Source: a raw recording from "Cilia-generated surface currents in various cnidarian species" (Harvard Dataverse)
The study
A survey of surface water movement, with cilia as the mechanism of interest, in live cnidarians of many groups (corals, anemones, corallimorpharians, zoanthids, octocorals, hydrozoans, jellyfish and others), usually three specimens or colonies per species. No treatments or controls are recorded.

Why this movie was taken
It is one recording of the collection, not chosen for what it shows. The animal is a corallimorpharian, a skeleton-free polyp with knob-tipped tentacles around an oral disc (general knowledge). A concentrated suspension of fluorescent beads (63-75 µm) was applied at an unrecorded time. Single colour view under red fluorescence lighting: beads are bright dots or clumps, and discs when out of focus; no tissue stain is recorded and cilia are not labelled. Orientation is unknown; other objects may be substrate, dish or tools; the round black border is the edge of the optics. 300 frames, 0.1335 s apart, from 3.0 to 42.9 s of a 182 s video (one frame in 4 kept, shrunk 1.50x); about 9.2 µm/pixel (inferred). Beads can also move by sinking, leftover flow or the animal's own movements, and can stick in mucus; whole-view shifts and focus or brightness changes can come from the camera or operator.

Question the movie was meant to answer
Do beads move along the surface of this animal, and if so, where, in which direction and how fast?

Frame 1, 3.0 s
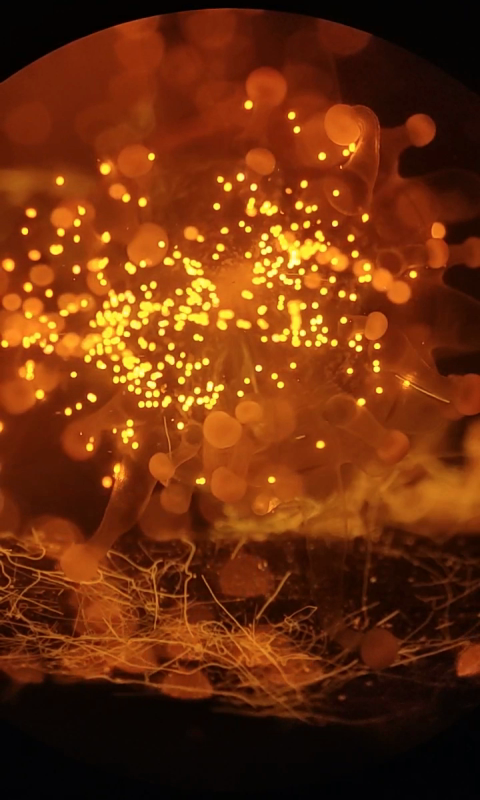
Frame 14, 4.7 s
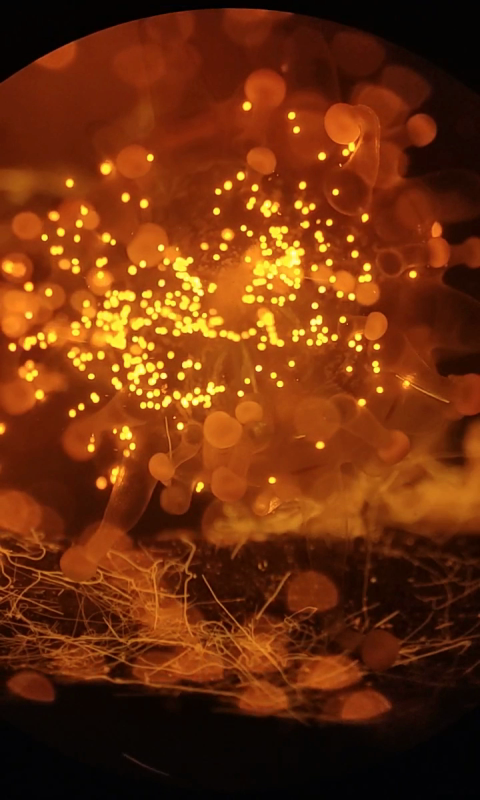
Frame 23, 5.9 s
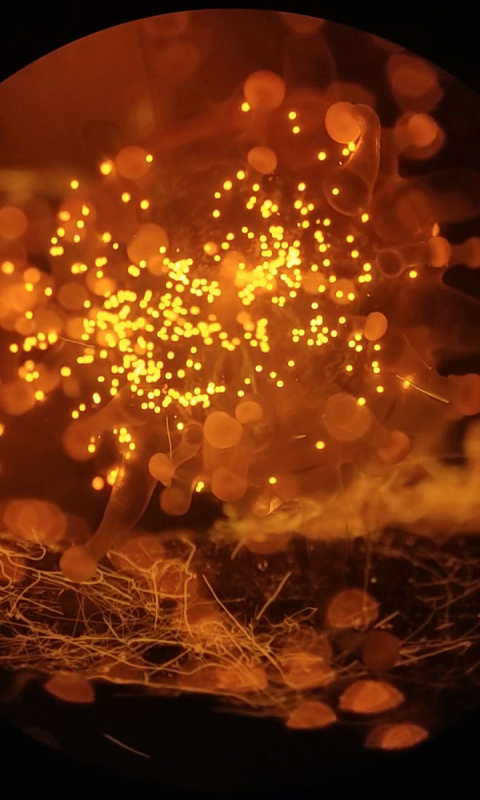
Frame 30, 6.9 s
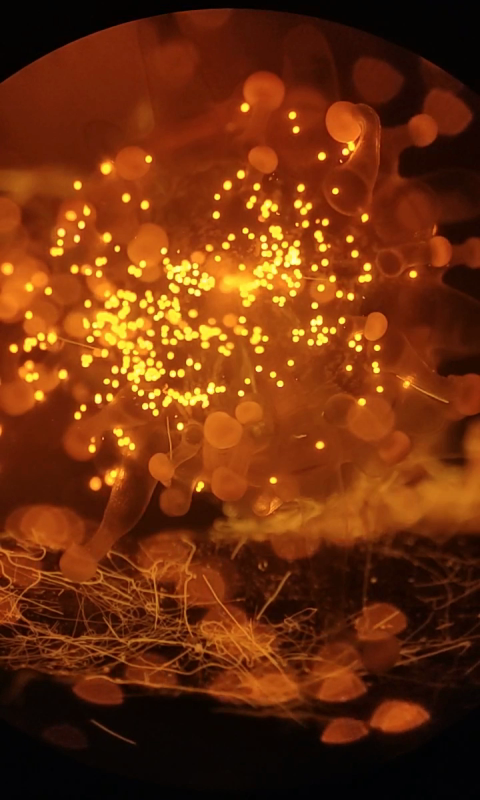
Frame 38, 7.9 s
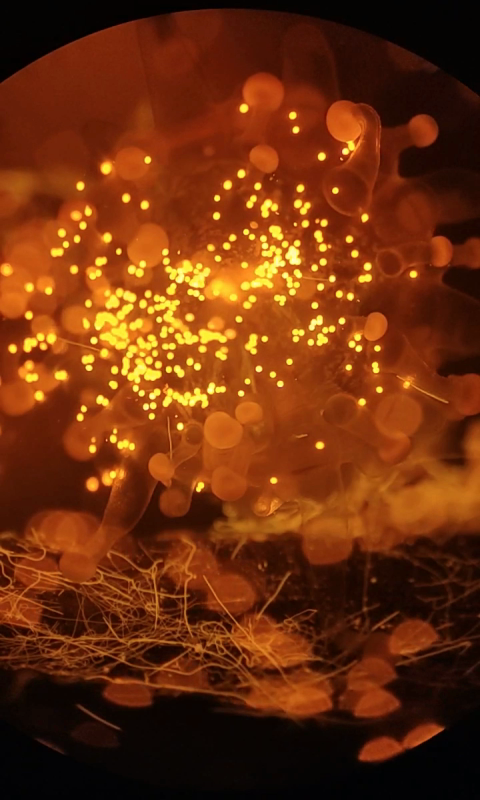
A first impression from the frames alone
In-and-out bead loop beside the mouth: fast inward lane, slower outward return. Seen: single sharp beads repeatedly run inward to the mouth rim (about 0.1-0.3 mm/s in the notes). Beads at the rim turn and creep outward beside the lane at about 0.03-0.1 mm/s, while neighbouring beads stay put. Established: in other hexacorals cilia make small vortices beside the mouth. Inference: the lane and its return are one ciliary loop half a millimetre across that samples particles at the mouth without swallowing them. Leftover flow is not excluded.

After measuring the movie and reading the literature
Beads turn back beside a corallimorpharian's mouth
Near this polyp's mouth some tracer beads run in, turn round and drift back out, and beads turn the same way in all three specimens filmed, though only a few were seen going round again and again, and whether cilia drive it was not tested.

What could not be tested comes first: cilia were not seen or arrested, there is no side view and no no-animal control, so the driver of this motion is inferred.

The claim was that beads run in to the mouth rim and creep back beside that lane, as one small ciliary loop. The motion is there. On the near flank, inward and outward beads share the same few hundred micrometres at the same time. Single beads turn both ways, checked by eye. After subtracting tissue drift, 38 of 280 tracks near the mouth reverse, against 5 of 781 further away. For the same bead at the same distance, the inward leg is about twice as fast, 57 against 30 um/s. But only 5 of 280 beads turn twice and none three times: a closed loop is pieced together from many beads here, not seen in one.

The other two specimens also show turning near the mouth, 52 of 252 and 27 of 289 tracks, on several sides of it. Repeated circling is clear in specimen 1 (11 of 252 with at least three reversals), thin in specimen 2 (3 of 289). The fast-in, slow-out difference is not general: weak in specimen 1, absent in specimen 2.

What drives it? Background water at the bottom of the main view runs one way and slows, while beads near the mouth go both ways and the outward speed holds. That favours a local pump, most likely cilia. Against that, moving beads become rare with time in all three movies, inward speed ends low in the main movie, and water at the top of the view changes direction. Beads are slightly heavier than water, so a sinking or sliding return is possible, and so is a passive eddy behind the mouth cone. Outward beads look blurrier than inward ones in two of three movies, which suggests two heights; the movies disagree on which arm hugs the tissue. Projection hides height and the short excerpt cuts circuits, but neither makes beads reverse. Whether particles are 'sampled' or refused is untested.

The source paper (PMC13111671) groups Pseudocorynactis as primarily or exclusively mouthward but mentions inward and outward regimes and 'turbulent situations' near the mouth in stellar polyps. I found no loops described for it in the text read; figures were not visible. The nearest paper opened reports ciliary vortices of 0.25-0.53 mm around black coral mouths (PMC13319206). What remains new is small: the same kind of turning in three of three Pseudocorynactis, with the same large bead carried round repeatedly in at least one.

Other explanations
1. Passive eddy of leftover flow past the raised mouth cone (about 0.15). For: background water still moves at over 100 um/s; movers thin out with time. Against: several sides, three specimens, two-way motion while the bottom background runs one way; authors filmed after the water settled.
2. Ciliary transport in, gravity return (sliding off the cone or sinking) (about 0.15). For: beads slightly heavier than water, sinking bounded only at under 1 cm/min (167 um/s), above the outward speeds; the slower outward arm and resting-like focus in the main movie. Against: in specimen 1 the arms have similar speed and outward beads are off the resting-bead focus. The direction of gravity in view is unknown, so this was not testable.
3. Beat reversal or separate surface tracts (about 0.04). Against: opposite motion at the same sites and times.
4. Tracking, drift, projection or excerpting (about 0.01 for turning itself). Identity: among tracks with at least 2 reversals, no other tracked bead came within 4 px in 4/5 main, 13/15 specimen 1, 4/5 specimen 2 (untracked blurred beads not counted). Drift was subtracted (37 px in specimen 2). No averaging was used for tracks. Projection cannot create reversals, but it hides height, so a vertical roll and a flat loop look alike. One frame in 4 or 5 is enough at under 3 px per frame; the 40-50 s excerpt cuts circuits short.

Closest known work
Nearest: PMC13319206 (opened in part; black corals). Ciliary flow rises to the mouth and extends laterally to the tentacles; vortices of 0.53 mm between mouth and neighbouring polyps, 0.25 mm at the open mouth, 0.28 mm in the second species; stirring flows called widespread in hexacorals with beating cilia; cilia inhibited as a control. Same: place, scale, topology. Different: another order; flow imaging with arrested cilia, neither available here. Left as new: turning in 3 of 3 Pseudocorynactis, and repeated circuits of single 63-75 um beads, mainly in specimen 1.
PMC7200650 (opened in part; Porites): 200-500 um ciliary vortices, absent with cilia suppressed; not described beside a mouth in the passages read.
PMC13111671 (opened, source paper): inward/outward regimes and 'turbulent situations' near the mouth; no loop described for this animal in the text read.
Lewis and Price, and Bouderlique et al.: seen only as cited in PMC13111671.
PMC12377810 (not opened): incoming flow in pulsating corals.

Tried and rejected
Fast-in/slow-out as a general feature: fails in specimen 2, weak in specimen 1; pooled near-mouth medians in specimen 1 are even the other way, out 46-53 v in 39-50 um/s. Sharpness to tell which arm lies on the tissue: resting beads match the outward arm in main and are sharper than both arms in specimen 1; a first, crowding-affected pass gave outward wider in all three, including specimen 2 (p=0.004), which did not survive restricting to isolated beads. Drift as the cause: subtracting it left the turning, cut specimen 1 far-field reversals from 81 to 14, and cut repeat reversals in specimen 2 (near, at least 2: 7 to 5). Periods of 5-21 s come from uncorrected tracks with a 6-px threshold; treat as rough. Searches on mouth recirculation gave nothing closer. The rest of the 182 s video was not available.

